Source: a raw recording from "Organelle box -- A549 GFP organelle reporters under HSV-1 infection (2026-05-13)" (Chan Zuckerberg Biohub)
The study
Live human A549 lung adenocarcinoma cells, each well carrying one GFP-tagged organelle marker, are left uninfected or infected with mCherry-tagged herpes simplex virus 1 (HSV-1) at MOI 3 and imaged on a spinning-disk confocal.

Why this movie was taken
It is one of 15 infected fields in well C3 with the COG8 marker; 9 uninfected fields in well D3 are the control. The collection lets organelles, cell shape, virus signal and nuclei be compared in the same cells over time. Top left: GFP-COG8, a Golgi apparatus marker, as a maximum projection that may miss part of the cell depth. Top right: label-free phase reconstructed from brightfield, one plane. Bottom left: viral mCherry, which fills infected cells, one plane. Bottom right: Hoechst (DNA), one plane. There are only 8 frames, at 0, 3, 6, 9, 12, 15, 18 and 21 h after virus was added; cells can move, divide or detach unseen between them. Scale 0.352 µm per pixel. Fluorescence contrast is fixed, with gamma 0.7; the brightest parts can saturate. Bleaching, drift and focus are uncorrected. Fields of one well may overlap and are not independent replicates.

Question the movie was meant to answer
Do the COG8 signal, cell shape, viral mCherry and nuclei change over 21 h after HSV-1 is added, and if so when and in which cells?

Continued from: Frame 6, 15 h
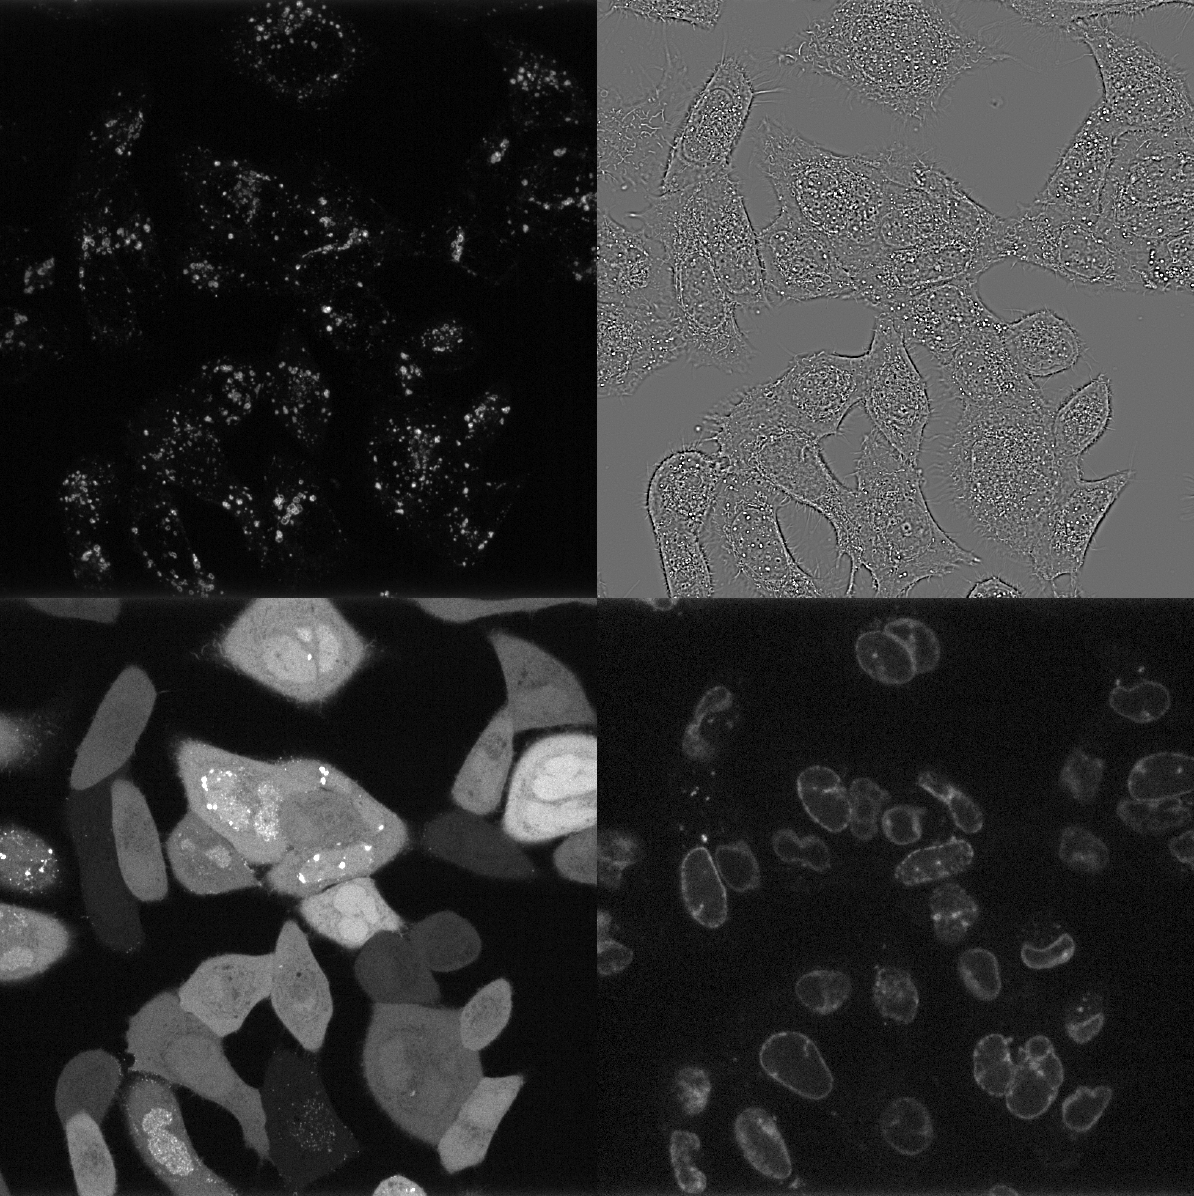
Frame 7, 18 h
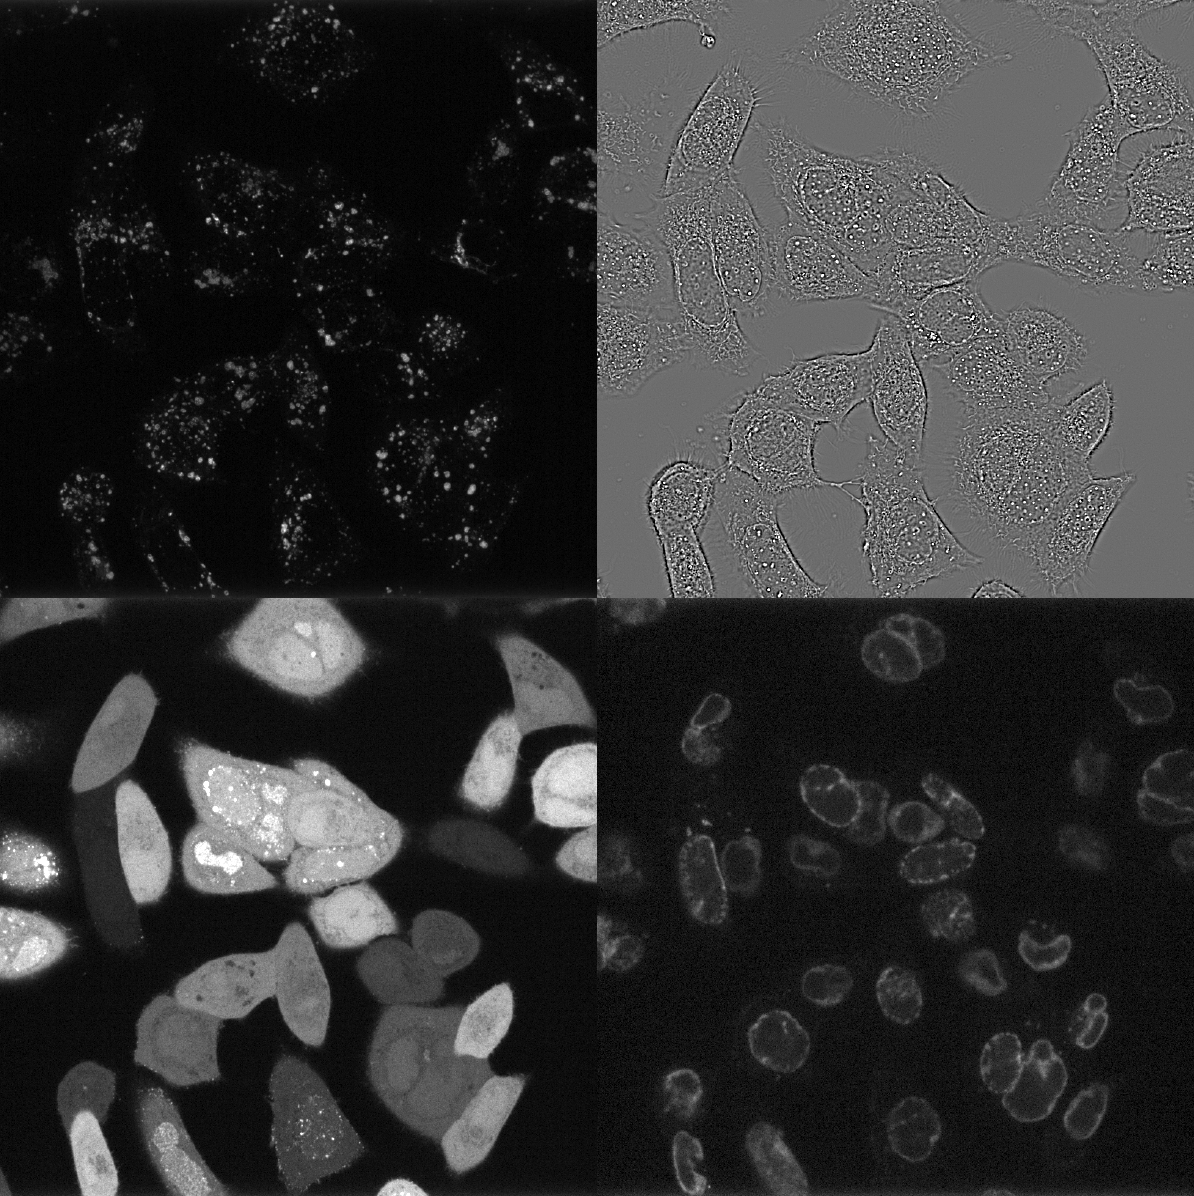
Infected cells are still loading viral protein, and the slow ones are catching up unevenly. Beside the central group, one cell's faint nuclear mCherry domains have become a single intense, branching mass, probably replication compartments that merged and concentrated the tagged protein. The recently speckled cell is brighter with coarser foci, supporting speckles as an early stage, yet two dim cells have barely changed.

The enclosed cell now matches or slightly exceeds its neighbours and has a sharp rounded border again. Mixing would not produce that excess, so its own expression explains it better than fusion.

COG8 is dispersing further: the last ribbon-like piece in the central group is now puncta, and some clusters are hazier. Bleaching may contribute to the dimming, but uninfected Golgi dim much less over the same time and do not break up.

Adhesion is now weakening locally. One cell has withdrawn its long process and become compact, leaving thin fibres. Another has enlarged mCherry-excluding holes, probably vacuoles, a possible sign of stress.

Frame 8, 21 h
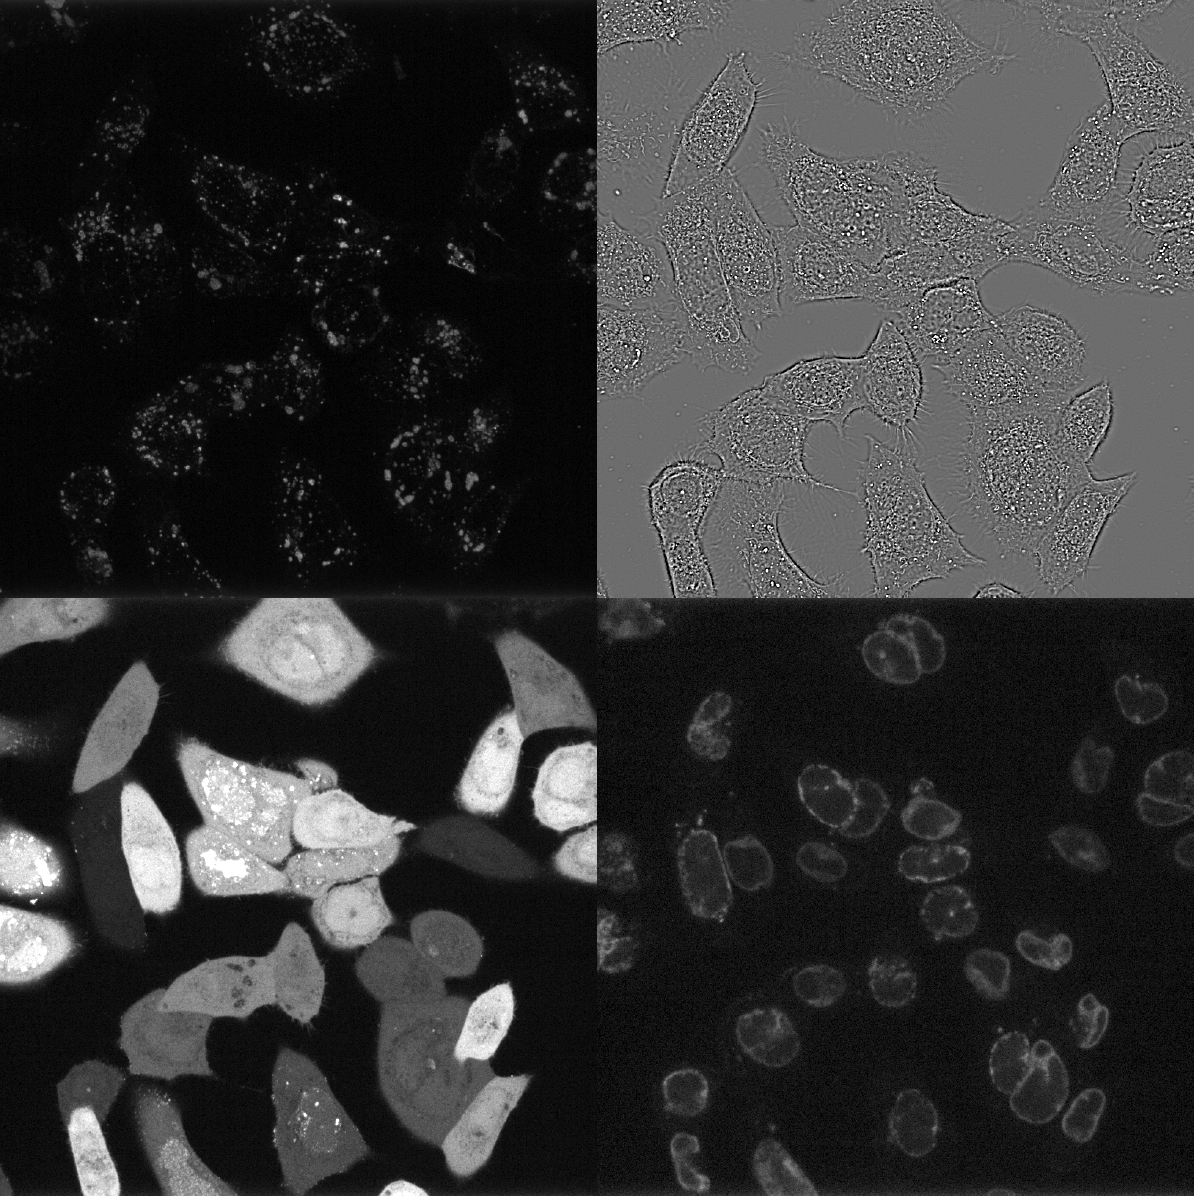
Infection is now straining some cell contacts as viral protein keeps building up. The enclosed cell has become clearly brighter than its neighbours behind a continuous border, so it has stayed a separate cell. The paired nuclei in the upper, large lower and central binucleate cells still share undivided cytoplasm, which fits lasting fusion there. The cell draped over the enclosed one has shrunk to a small lobe beside a compact DNA fragment, suggesting retraction and perhaps death, although part of it may lie outside the plane. The positive cell below has rounded, opening a gap, and a spindle-shaped cell has shortened onto retraction fibres. Most others remain spread, with no widespread detachment.

Tagged viral protein is still gathering in some nuclei. The branching mass has become a larger, brighter body with small patches beside it, though it saturates and hides any inner structure, and the late speckled cell has coarser foci. In the top cell the nuclear foci stand out less because the surrounding protein has kept rising, so there the protein is becoming more evenly spread.

COG8 remains scattered and dimmer, by more than uninfected fields lose. Of the two dimmest cells, one keeps a compact cluster and the other has puncta, so reporter level still does not predict Golgi state.

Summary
A549 cells normally hold their Golgi beside the nucleus through microtubule-based transport, and at 0–3 h most COG8 sat in compact clusters or ribbons. Two presumed daughter cells even regathered theirs after division. By 6 h HSV-1 gene expression was visible in about seven cells, and many cells, including mCherry-negative ones, had retracted and held swollen, ring-like Golgi. Some neighbours probably fused between 3 and 9 h, bringing their nuclei together and their Golgi into one cluster. By 9 h most cells were positive and by 12 h nearly all, while many nuclei had DNA pushed into rims around hollow interiors, probably by growing replication compartments. In some nuclei mCherry gathered into speckles, foci or large domains. Golgi breakup spread from 6 h and continued to 18 h, the COG8 pieces in the field rising from about 70 to over 300. Individual cells respread between 9 and 15 h, but cell cover stayed near 60%, against 75% at 3 h. A few cells retracted again at 18–21 h, yet most stayed attached, so the host cell kept accumulating viral protein long after its Golgi and nucleus were reorganised.

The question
Largely answered. All four features changed, and three uninfected fields did not share the changes: they stayed at mCherry background, kept compact or ribbon Golgi, showed no hollow nuclei, and spread to cover about 95% of the field while their nuclei became more numerous. Viral mCherry appeared between 3 and 6 h in a few cells, in most by 9 h and in nearly all by 12 h. Nuclear hollowing began in some cells by 6 h and was widespread by 12 h. COG8 swelled at 6 h and dispersed in most cells between 6 and 15 h, with a few compact clusters persisting. Cell shape changed most at 6 h, partly recovered, and changed locally at 18–21 h. COG8 also dimmed by about 57%, against 14–30% without virus, so bleaching alone is unlikely to explain it. A second infected field behaved alike, but there is one well per condition, and focus and three-hour gaps still limit order within cells.

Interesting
Retraction preceded detectable reporter. Cells, including mCherry-negative ones, withdrew by 6 h, and uninfected cells did not. Entry or immediate-early proteins may weaken adhesion, or the inoculum itself may. I am confident of the change, not the cause. Compare UV-inactivated virus and mock inoculum, imaging every 10 minutes with an actin or focal-adhesion marker.

Golgi breakup did not track mCherry level. At 9 h a strongly positive cell kept a ribbon while faint cells had fragments, and of the two dimmest cells at 21 h one had a compact cluster. In other work HSV-1 detaches microtubules from their organising centre before the Golgi fragments late in infection [PMC7948757], and ICP0 dismantles microtubules [PMC2882321], so infection stage may set the timing. Fairly sure. Co-image microtubules and ICP4, with and without a viral polymerase inhibitor.

Probable fusion merged Golgi. Three pairs of cells came to share mCherry and one COG8 cluster beside paired nuclei, while an enclosed neighbour stayed separate. Paired nuclei also occur without virus, so the Golgi merging is the stronger evidence. Fairly sure. Mix cells carrying two cytoplasmic colours, with a gB-blocking antibody.

Some early expressers plateaued. One of the three strongest cells at 6 h barely rose after 12 h and gained mCherry-free holes, and the large lower cell levelled off, while the top cell kept rising and cells faint at 12 h overtook them. Synthesis may shut down, or spreading and focus may mislead. Moderately sure. Measure whole-volume mCherry and virus yield per cell.

